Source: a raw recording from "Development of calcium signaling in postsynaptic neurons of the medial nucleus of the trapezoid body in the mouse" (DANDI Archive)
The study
The MNTB is an auditory brainstem relay of glycinergic neurons, each driven by a giant glutamatergic synapse, the calyx of Held. The authors image calcium in slices from mice aged one day to three weeks, spanning hearing onset (about day 12), while giving transmitter receptor agonists or trains of electrical stimuli.

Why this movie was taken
It is one of many recordings made to compare receptors and ages, not chosen for its content. DHPG, an agonist of group I metabotropic glutamate receptors, is applied to a slice from a male mouse at postnatal day 7, before hearing onset; application time and dose are not stored. Widefield GCaMP fluorescence brightens as calcium rises. Left: fluorescence, not bleach-corrected. Right: dF/F against the first 40 s, roughly bleach-corrected; dark grey is no change, black -24.2%, white +72.7%. Paired light and dark edges suggest movement, slow darkening may be bleaching, and horizontal bands or uniform shifts may be optical. Motion is uncorrected. There are 100 frames over 617.6 s (every second raw frame, roughly 6 s apart), with a time jump after frame 22 (listed as 20.5 s). Pixels are binned 4x4; scale not recorded; orientation may be altered.

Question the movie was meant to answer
Does calcium in MNTB cells change during a recording with DHPG at this age, and if so when and in which cells?

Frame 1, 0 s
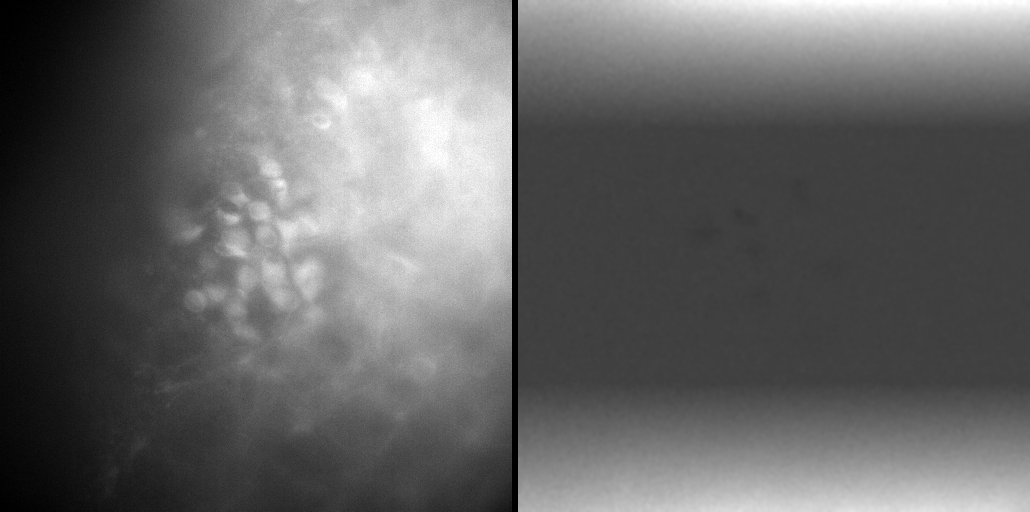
The MNTB relays auditory timing as inhibition: each glycinergic principal neuron is driven by one calyx of Held, a glutamatergic terminal wrapped around its soma. In other work the calyx is already large by P7, though still maturing, and before hearing it carries bursts that start in the cochlea, an input this slice has lost. DHPG bypasses the calyx and activates mGluR1/5 directly. These receptors typically couple through Gq and phospholipase C to IP3, which releases calcium from the ER; calcium entry through the plasma membrane may add to this. The experiment asks whether P7 cells have this pathway working.

The compact group of rounded somata is probably a cluster of principal neurons. Several have a dimmer centre, consistent with GCaMP kept out of the nucleus, while haze from labelled tissue out of focus hides cells elsewhere. Brightness alone cannot rank their calcium, because expression and depth also differ.

The cells appear to be near rest, with dF/F almost flat across the cluster. A few soma-sized patches sit slightly below their own 40 s average, so those cells may become more active within the baseline, although slight movement could do the same. The bright bands at both edges span cells and neuropil alike, so they are optical rather than calcium.

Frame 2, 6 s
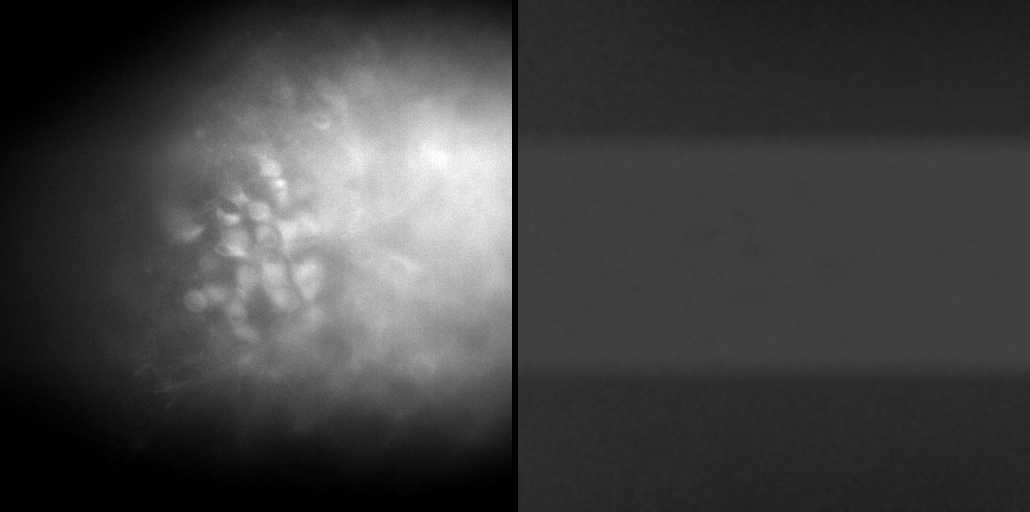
The cluster of somata stays near rest, with no calcium rise in any cell that stands out from its neighbours. This fits neurons that have lost their cochlear drive and show no sign yet of mGluR1/5 activation, although the time of DHPG application is unknown.

The few soma-sized patches that began slightly below their own average are still faintly visible but closer to it. That could be a small, slow recovery of resting calcium in those cells, but the change is too weak to call, and a slight settling of the tissue would look the same. The somata keep their positions and their dimmer centres.

The bands at both edges have switched from bright to dark within 6 s, with straight borders that cut across cells and neuropil alike. This supports the earlier reading that they come from the illumination or camera readout, so calcium can be judged only in the central strip, which holds the main cluster.

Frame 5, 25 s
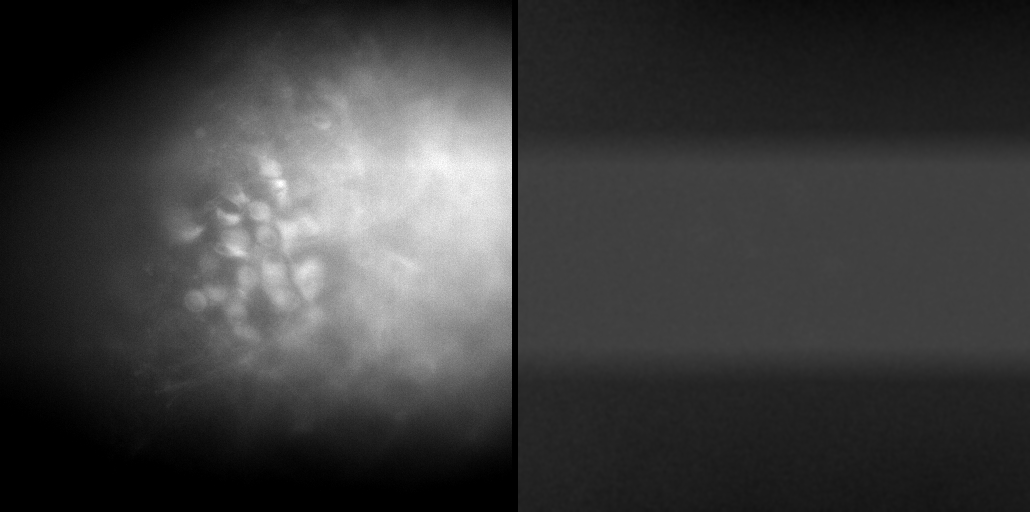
A small group of principal neurons is gaining calcium slowly, while most stay at rest. About six somata, among them the large inner soma, one in the middle of the cluster, a lower one, one near the top and a crescent-shaped outer one, began roughly 0.5-2% below their own average. They cross it near 19 s and stand 0.3-0.8% above it by 25 s, while other somata stay within about 0.2%. Their early dip was therefore the foot of a steady climb, not a brief adjustment, and the tissue has moved too little to produce it.

Because these times fall inside the 40 s reference, flatness in the other cells means each is holding close to its own baseline, not that its absolute calcium is low. A climb this slow could be ER release or entry through the membrane, and it was already under way when the recording began. In striatal neurons, mGluR5 and IP3 receptors drive slow rises of this kind without any added agonist [PMC6927941], so the climb alone does not mean that DHPG has arrived. Brief calcium transients from isolated spikes could fall between samples 6 s apart.

The edge bands vanish, return wider and then narrow again across cells and neuropil together, which confirms that they are optical.

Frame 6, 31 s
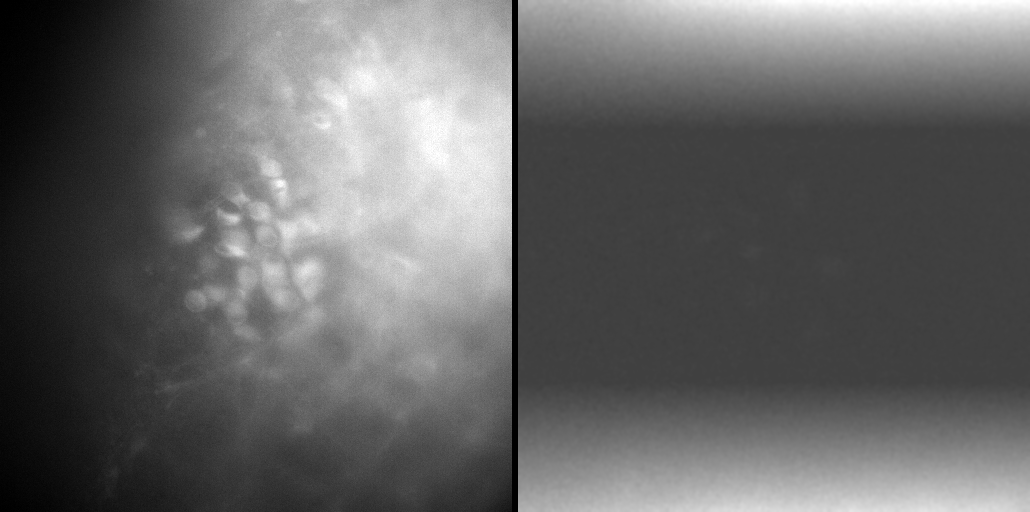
The slow calcium gain continues in the same few principal neurons. The large inner soma and the one in the middle of the cluster now stand about 1.1-1.3% above baseline, and the top, lower and crescent-shaped somata about 0.6-1.0%, each a little higher than 6 s before. The change is small but exceeds the sample-to-sample noise of about 0.1%, and it extends the climb seen since the first samples. The somata have barely moved and their neighbours do not dim or brighten with them, so a focus shift explains it less well than a rise in somatic calcium, perhaps spontaneous or driven by weak mGluR1/5 signalling.

The other somata and the neuropil between them stay flat, so there is no cluster-wide response to DHPG. Cells beyond the cluster look brighter only because the edge bands have flipped from dark to bright, an optical change that says nothing about their calcium.

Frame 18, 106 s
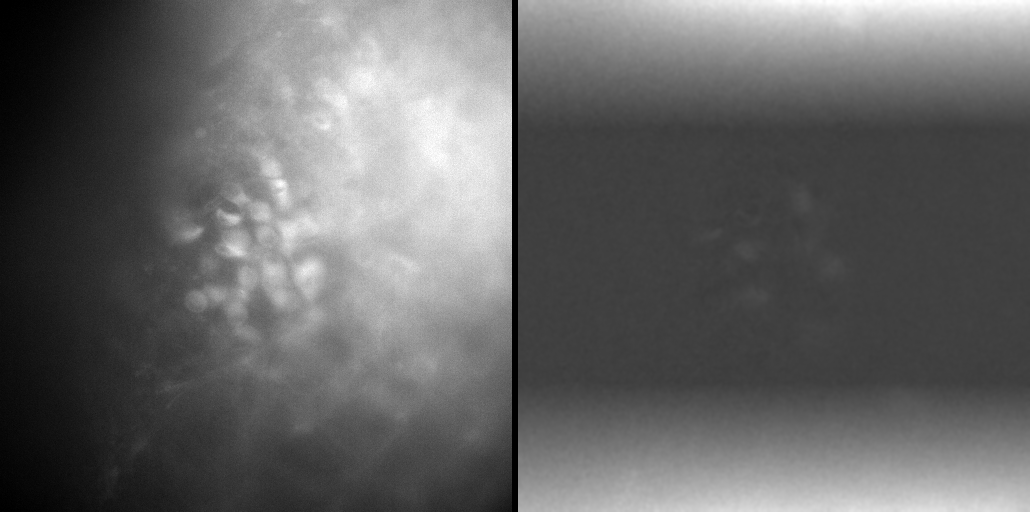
A small subset of the principal neurons has made a slow, lasting gain in GCaMP signal, probably a real rise in calcium. The middle, top, large inner and lower somata climb together to about 3-4% above their surroundings by 62-87 s, with weaker gains in the crescent-shaped outer soma and a blurred one at the lower inner side. They have since flattened. Because the signal includes haze from other depths, the true change in each cell is probably larger.

From about 81 s two more blurred patches begin to rise between the top soma and the large inner one, reaching 1-2% by 106 s. These lag the first group by over a minute, so the cells are not answering one common signal.

A climb over a minute followed by a plateau fits ER release prolonged by calcium entry better than spike-driven transients. The gains began inside the baseline, so they are as likely to be spontaneous as caused by DHPG. Fine light and dark edges outline a crescent-shaped soma, but the slice has shifted only very slightly, too little to make soma-filling gains. Most neighbouring somata and the neuropil remain flat.

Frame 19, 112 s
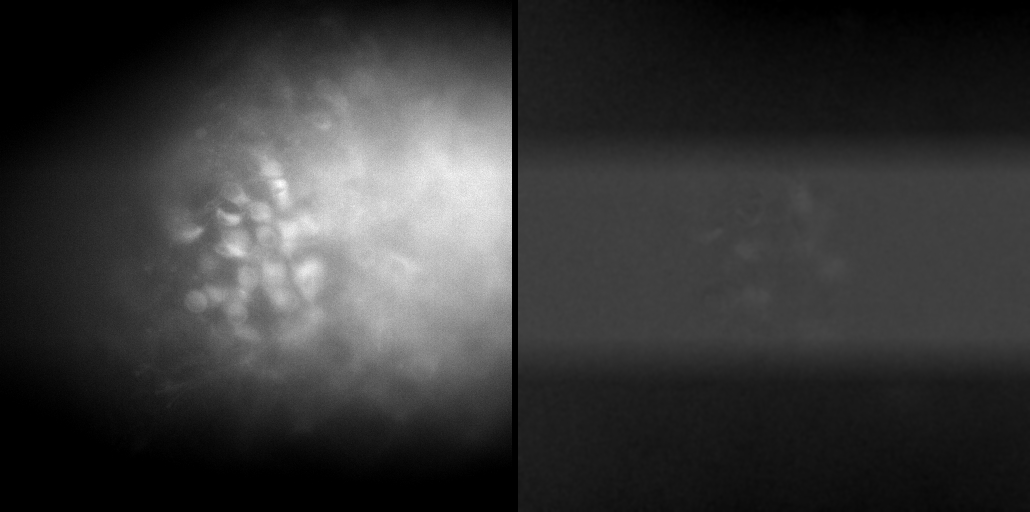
The first group of principal neurons holds steady at about 3-4% dF/F over the large inner soma, the middle of the cluster and its top, while most neighbours and the neuropil stay flat. Nothing falls back within these 6 s, as a brief spike-driven transient probably would.

The two later patches, between the top soma and the large inner one, are still climbing, to about 1.7 and 2.4%. Their blurred outlines suggest cells below the focal plane. Calcium is therefore still rising in some cells while it has levelled in others, which suits independent slow release in each cell better than a shared drift in focus. Weak mGluR1/5 signalling and spontaneous activity both remain possible.

The crescent-shaped somata on the cluster's outer side carry thin, bright and dark dF/F edges. A real somatic calcium rise should fill the cytoplasm rather than trace its rim, so slight displacement contributes there. The dark edge bands are the optical flip again and do not mean calcium has fallen in the cells they cover.

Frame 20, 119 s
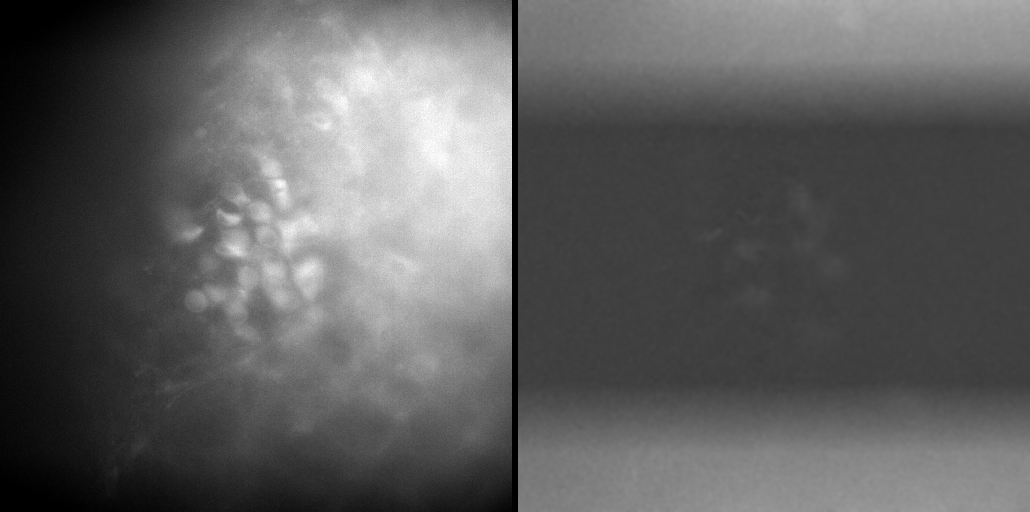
The later-starting cells keep gaining calcium while the first group begins to ease. The two blurred patches between the top soma and the large inner one reach about 2.1 and 2.8%, and have now risen for some 40 s. The middle and large inner somata have slipped by about half a percent from their maximum, the top one has eased slightly, and the lower one still holds. Each cell thus runs its own slow course, which a common focus change or bleaching would not produce. Sustained mGluR1/5 signalling could hold calcium up this way, but so could spontaneous ER release or ongoing firing, and no cell shows an abrupt rise that could mark the arrival of DHPG.

The crescent-shaped outer somata still show thin dF/F edges, so slight displacement contributes there. Somata and neuropil beyond the cluster look much brighter, but they rise together within straight-edged bands, an optical flip rather than a calcium wave. The extra light does show more rounded somata outside the cluster, so labelled cells extend further than the central group, though their calcium cannot be judged while these bands alternate.

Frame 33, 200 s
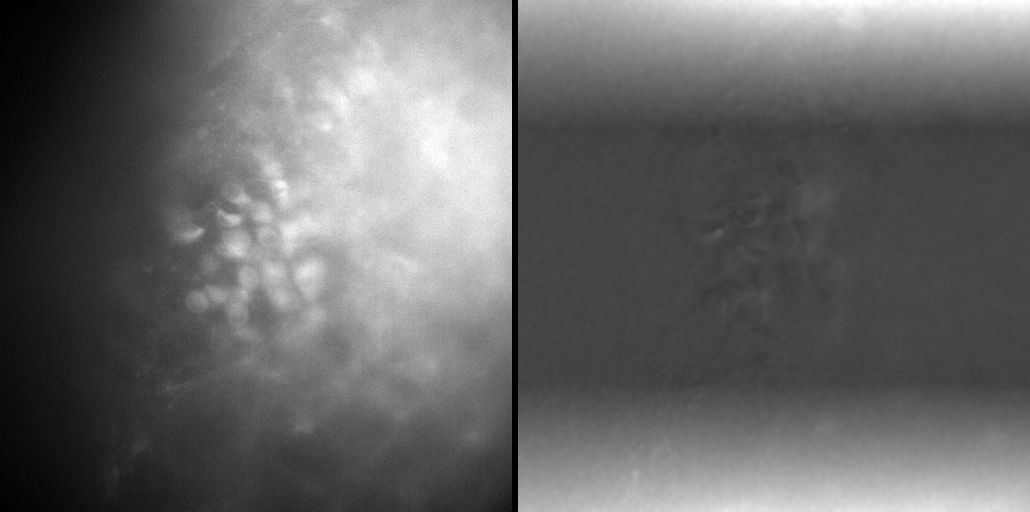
Another neuron makes its own calcium rise while the first group recovers, and light over the whole field changes in between. A diffuse patch beside the upper inner somata, probably an out-of-focus neuron, is flat until 162 s, then climbs to about 5% by 187 s and holds. A second soma, just below the large inner one, begins to rise from about 187 s. The middle soma has meanwhile fallen from 3.5% to near baseline and the large inner one to about half its gain, a slow recovery lasting over a minute.

Starting at a sampling gap after 131 s, labelled and nearly unlabelled tissue brighten by a similar absolute amount, which is optical rather than calcium and may accompany a change of solution. Other DHPG recordings of this age show a comparable step. From 156 s the labelled, hazy tissue on the cluster's inner side brightens much more, peaks at 162-168 s at roughly 2% above that step, and has lost over half of this by 200 s. That could be a brief calcium response in neuropil and deep cells soon after DHPG arrived, although a lamp change is not excluded.

Paired bright and dark edges also spread through the cluster as the slice drifts, so rimmed somata still cannot be read as calcium.

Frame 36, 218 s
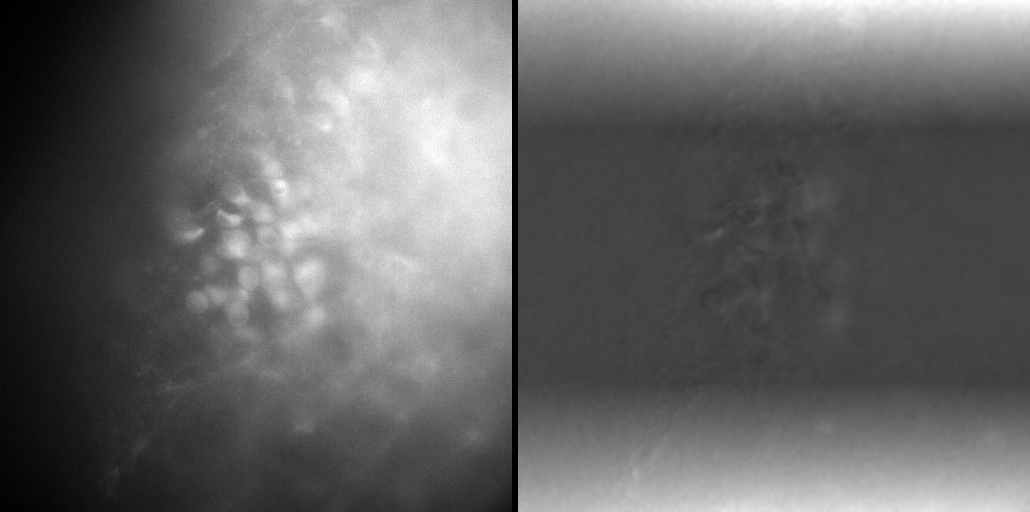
One principal neuron, just below the large inner soma, is in the middle of a calcium rise of its own. Its dF/F patch grows from about 1.4% at 200 s to 5% at 218 s, and its soma also becomes brighter and rounder in the raw fluorescence. The gain fills the cell body without a dark partner edge, so lateral displacement explains it less well than it explains the crescent-shaped cells. The soma moving into focus remains possible.

A climb over some 30 s is slow for a single spike-driven transient. It would suit gradual ER release through mGluR1/5, but repeated firing or spontaneous calcium release could produce it too.

A second soma, the large one in the middle of the cluster, also starts to lift, to about 1.6%, still too weak to call alone. The diffuse patch near the upper inner somata holds at a little over 4%, and the large inner soma slips further toward baseline. Neighbours rise, hold and recover side by side, so the activity is asynchronous and a shared DHPG response is not evident.

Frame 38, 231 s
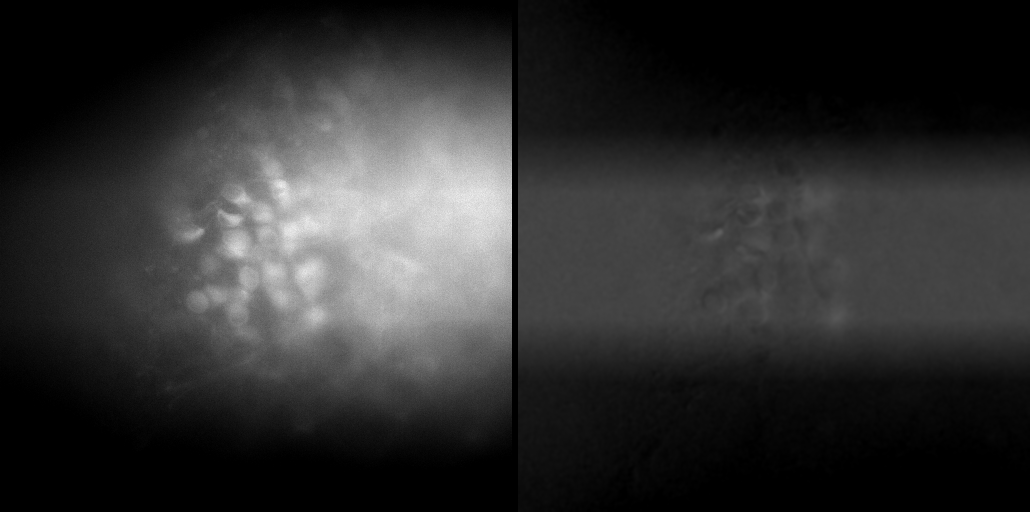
The neuron just below the large inner soma reaches its peak, and a second soma joins it. The first levels at about 5.5% at 225-231 s, some 40 s after it began to rise, longer than a single spike-driven transient would probably last. Slow ER release through mGluR1/5, prolonged calcium entry or repeated firing could sustain it, and so could a soma that has settled into focus. A dark optical band reaches close to this cell at 231 s, but its contrast with tissue at the same level is unchanged.

The large soma in the middle of the cluster doubles its gain, from about 1.6% at 218 s to 3% now. It fills from within rather than along one edge, so a calcium rise is more likely than displacement. A narrow spot above it also brightens, but lies among motion edges and stays uncertain.

The large inner soma remains near baseline despite being a neighbour of the first cell, and most other neurons keep only their motion edges. The diffuse patch beside the upper inner somata eases slightly, to about 4%.

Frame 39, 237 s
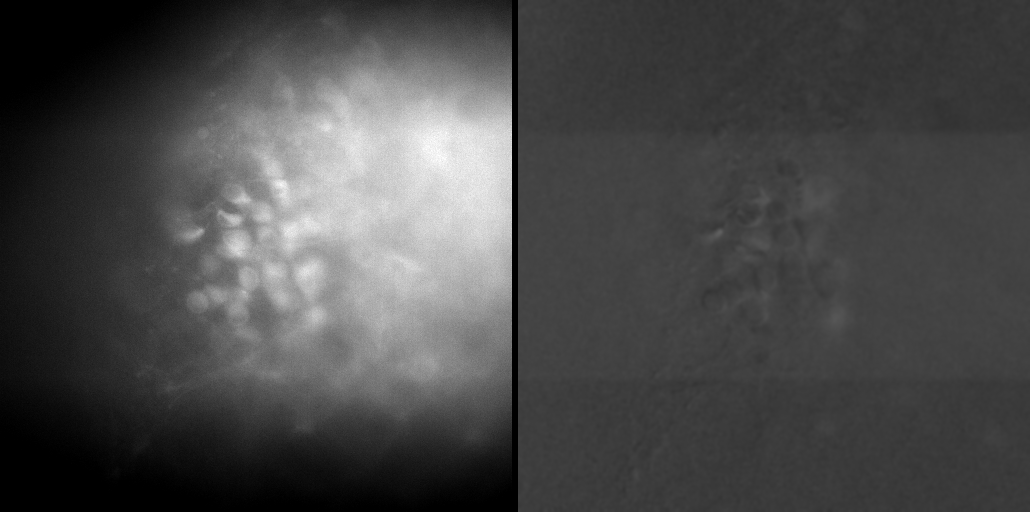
Two principal neurons now hold or build calcium while a third recovers. The soma just below the large inner one stays near 5.3%, with no strong dark partner edge, although a lasting change in focus is not excluded. The large soma in the middle of the cluster keeps climbing, to about 4%, and has taken some 20-30 s to get there, the same gradual pace as the earlier risers. The large inner soma shows mainly a darker rim, a sign of displacement.

The diffuse patch beside the upper inner somata is still present but weaker, near 3.7% after almost 5% at 187 s, so calcium there is probably being cleared slowly.

With the bands nearly balanced, tissue outside the cluster is mostly flat in dF/F, apart from a few very faint, soma-sized spots that need to persist to count. Fine processes beyond the cluster's outer side carry thin edges too, so the drift involves the slice, not just certain cells. There is still no synchronous response of the cluster to DHPG.

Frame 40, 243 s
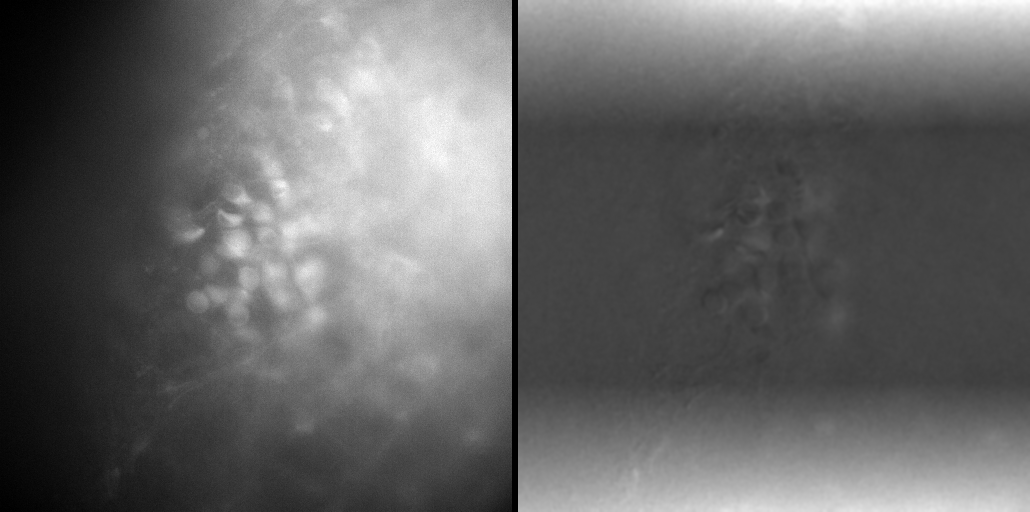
The large soma in the middle of the cluster keeps gaining calcium, to about 5% dF/F, and now matches the neuron just below the large inner soma, which holds at 5.3%. The two began more than 20 s apart and are not neighbours, so each is probably following its own release or firing rather than a common step. A steady raised level and a lasting change in focus would look alike in the second cell, but the middle soma's continued growth as drift stays slow favours calcium. The diffuse patch beside the upper inner somata goes on fading. None of this shows that DHPG has acted.

Two faint, soma-sized spots outside the cluster did persist. They coincide with small bright bodies in the raw fluorescence, probably out-of-focus cells, and stand slightly above their surroundings both in the weakly dark band at 237 s and in the bright band now. Band flicker alone should not keep the same sign, so a small local gain is possible, from calcium or from drift in depth.

Within the cluster, the rimmed and crescent-shaped somata keep their thin paired edges, so displacement still explains most of that pattern.

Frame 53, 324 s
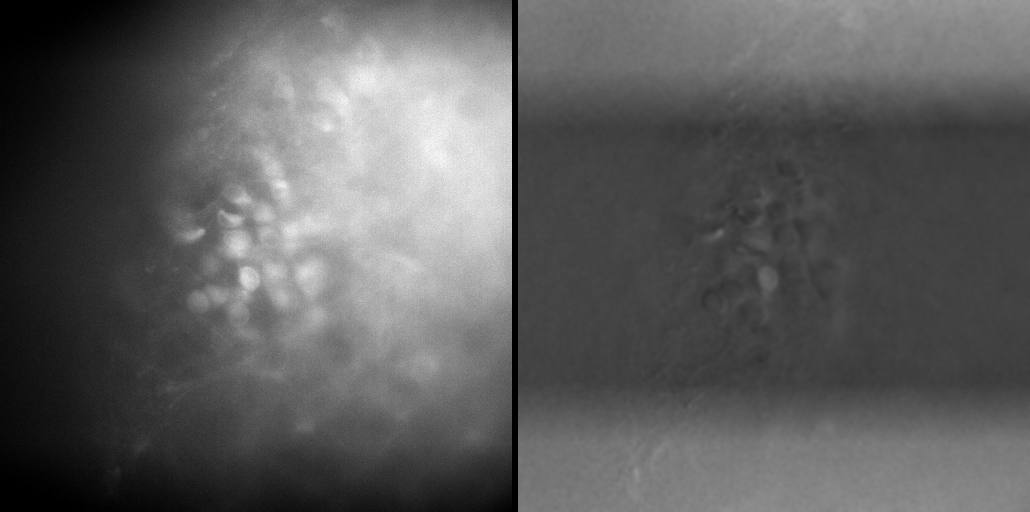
One principal neuron in the lower middle of the cluster, previously nearly flat, now shows the clearest calcium rise so far. Its GCaMP signal lifts to about 1% at 250 s, 4.5% at 262 s and 10% at 281 s, peaks near 11.7% at 306-312 s and has just begun to ease at 324 s. The gain fills the soma, which also brightens in raw fluorescence without a matching dark edge, so displacement is a poor explanation.

The large middle soma above it reaches 7% by 274 s, then slips to about 6%. The candidate below the large inner soma falls to half its peak by about 306 s, and the diffuse patch beside the upper inner somata returns to baseline, some 150 s after it began. These slow rises and recoveries in separate cells look like the same kind of event at different stages.

A climb over tens of seconds and a fall over a minute or more would suit ER release sustained by calcium entry. In striatal neurons, spontaneous mGluR5-dependent events of this kind last up to about 300 s [PMC6927941]. Repeated firing, or failing calcium control in a stressed slice neuron, could look the same. Most other neurons stay flat or motion-edged, so activity is asynchronous rather than a common DHPG response.

